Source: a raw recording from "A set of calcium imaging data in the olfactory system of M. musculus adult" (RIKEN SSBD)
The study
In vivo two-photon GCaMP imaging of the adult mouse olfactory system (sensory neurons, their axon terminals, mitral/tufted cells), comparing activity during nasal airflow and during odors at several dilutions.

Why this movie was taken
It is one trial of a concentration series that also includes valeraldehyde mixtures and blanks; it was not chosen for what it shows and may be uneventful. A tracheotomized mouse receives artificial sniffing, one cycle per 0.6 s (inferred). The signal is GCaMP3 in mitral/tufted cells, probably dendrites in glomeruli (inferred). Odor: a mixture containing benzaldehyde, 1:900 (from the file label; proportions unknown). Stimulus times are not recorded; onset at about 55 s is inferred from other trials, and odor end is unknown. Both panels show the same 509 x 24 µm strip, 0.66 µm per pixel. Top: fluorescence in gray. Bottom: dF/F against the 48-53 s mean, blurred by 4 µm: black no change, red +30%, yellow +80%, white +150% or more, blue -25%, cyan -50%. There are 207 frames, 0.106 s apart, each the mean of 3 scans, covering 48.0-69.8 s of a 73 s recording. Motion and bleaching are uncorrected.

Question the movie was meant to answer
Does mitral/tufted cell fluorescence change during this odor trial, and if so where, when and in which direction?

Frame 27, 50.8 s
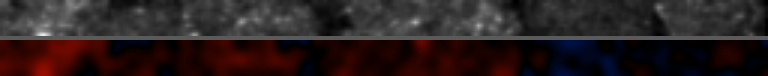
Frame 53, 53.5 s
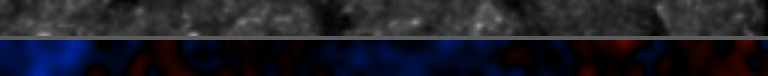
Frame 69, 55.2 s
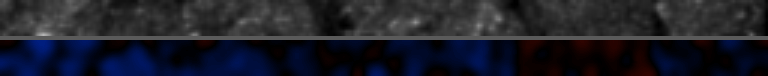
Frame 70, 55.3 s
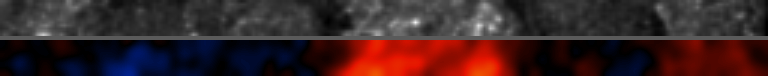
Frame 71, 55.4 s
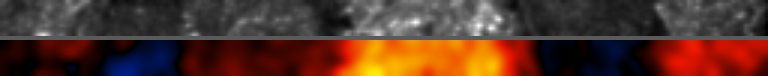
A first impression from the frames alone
Odor moves the sniff phase of two glomeruli in opposite directions, reversibly. The traces in the notes put end-glomerulus pulses about 0.2 s later and mid-strip pulses about 0.2 s earlier in the sniff cycle during odor than before, with both returning afterwards and no shift in the blank trial. A third of a cycle is about two frames, so it is resolvable but coarse. Opposite signs under a fixed airflow cycle argue against tissue movement or a pump-timing change. Inference: airflow-driven and odor-driven inputs to the same dendrites may arrive at different phases and odor swaps which dominates, or inhibition trims one side of the pulse. Odor could thus be encoded in timing where the mean calcium change is small.

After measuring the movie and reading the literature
Odor reverses sniff timing in two bulb glomeruli
When an odor mixture is given to a mechanically sniffed mouse, the small calcium pulse that each sniff causes comes about a quarter of a second later in one patch of smell-relay dendrites and about a fifth of a second earlier in another, while a third patch nearly keeps its timing; in this trial, but not after the two strongest doses of a second mixture, the timing is almost back within about 8 seconds.

The cause of the shift was not testable here: there is no airflow trace, no identified cells and no manipulation. What can be tested is the timing, and it changes as the first reader said.

Each artificial sniff raises calcium a little in most territories of this strip, even without odor. Before odor the left-end and mid-strip territories peak almost together, at 0.439 and 0.425 s of a 0.599 s cycle. During odor they peak at 0.673 and 0.237 s. Cycle-by-cycle peaks give the same answer. Opposite shifts appear in 3 of 4 odor trials from one mouse, one of them weak, and in 0 of 1 blank; in the fourth the mid-strip rhythm is silenced by odor.

Processing is not the source. The recording rate, about 28 Hz averaged three scans at a time, leaves 5.7 frames per cycle: coarse, but one averaging for all territories cannot move two in opposite directions. The blur acts in space, and the excerpt includes 7 s of baseline. Undoing the gamma or not, taking medians, or regressing out lateral motion changes nothing; no frames repeat. A simulated fixed-timing rhythm on the real slow trace shifts by at most 0.016 s in these two territories in this movie. Motion in depth is not measurable.

'Reversible' needs narrowing. By 67-69.8 s both territories are within 0.035 s of baseline in 2 of 4 odor trials; after the two strongest valeraldehyde mixtures they are not. In this movie the left end does not retrace its path but passes near zero amplitude and goes round the cycle. Its 141-degree shift is 'later' only by its path at onset and by the weakest valeraldehyde trial. Another territory, D, shifts and does not return. The stable reference loses half its amplitude during odor.

The likely explanation is that odor-driven excitation and inhibition, with their own timing, add to or replace an airflow-driven rhythm. The mid-strip advance fits a known effect: excitatory odors advance putative mitral spikes by about 60 ms (PMC7378796). The left-end delay could be late odor input or rhythmic inhibition; its trough follows the peak of a strongly excited neighbour in 3 of 4 odor trials. Its shift is alike above and below baseline in 2 of 3 comparable trials but not in the third, so inhibition is not excluded.

Beyond the nearest paper I could open, what remains is a large delay beside an advance in neighbouring territories of one mouse. That is probably the source's own subject: the files are named Fig6-S6, and the likely paper is titled 'Mechanosensory-based phase coding of odor identity in the olfactory bulb' (citation), which I could not read. Real, well controlled, but probably not new.

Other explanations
1. Rhythmic lateral inhibition in A. For: from the fits of a check, A's odor trough follows B's peak by about 0.06-0.08 s in 3 of 4 odor trials (not Val 1:8100), and A's mean falls below baseline late in or after odor. Against, narrowly: A's shift is nearly the same with mean above and below baseline in 2 of 3 trials where both occur (Bz900 +0.213/+0.226; Val 1:300 +0.256/+0.261); in the third (Val 1:8100) it differs, +0.155/+0.053. 0.4, not separable.
2. Pump timing change at odor switch: reference territory moves at most 0.025 s in the 57.5-61.3 s window in 4 of 4 odor trials, and signs are opposite. 0.02.
3. Detrending: null far below the shift for A and for C where its rhythm is strong. <0.01.
4. Lateral motion: regression leaves shifts unchanged. Z motion or focus: untested; opposite signs and a stable neighbour make it unlikely. 0.04.
5. Out-of-focus light from B: B peaks at 0.31 s, so it cannot take A to 0.67 s or C past it to 0.24 s. 0.02.
6. GCaMP3 kinetics or nonlinearity: B triples with no shift beyond its blank drift; can bias phase but not give both signs. 0.03.
7. Different dendrites within a territory recruited by odor: untested, compatible with the data; it is a form of the best explanation.

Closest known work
Nearest opened: PMC7378796 (opened), whole-cell recordings. Putative mitral cells advance spikes with excitatory odors (268.6 to 206.7 ms after inhalation, anesthetized); putative tufted cells do not (150 vs 160 ms). Same: odor advances sniff timing of some M/T output and leaves other output unchanged. Differs: single cells, smaller advances, no large delay, no territory map. Left as new relative to it: a large delay beside an advance in neighbouring territories, in one mouse.
Not opened (no open copy found): Iwata et al. 2017, very probably the source, phase coding of odor identity by title; it may contain all that is left.
Others opened: PMC6597857, two-photon imaging with artificial inhalation, diverse latencies and inhalation-linked suppression, clean-air responses rare. PMC3432043, odor changes respiratory discharge pattern type in some rat M/T cells. PMC12236928, MTCs of late-activated glomeruli are suppressed, which fits the inhibition rival. PMC13116878, citation only. PMC6325545, PMC8578712, PMC8007577, PMC7485133, PMC6003246, PMC9816207 opened by keyword, nothing comparable found.

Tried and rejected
Polynomial order, fixed-phase null, patchwise phase, single-cycle peaks and blank drift; no gamma inversion, spatial median, lateral-motion regression and repeated-frame check: none removed the A and C shifts. E as 'end glomerulus': no reliable shift in Bz900, +0.227 s in Val 1:100. Straight phasor path as proof of two sources: rejected, inconsistent. B's -0.05 s as a small odor shift: rejected, same in blank. 'Same shift above and below baseline' as a general rule: narrowed to 2 of 3. Correction to my first version: motion was in columns of about 2 µm, not 0.66 µm.

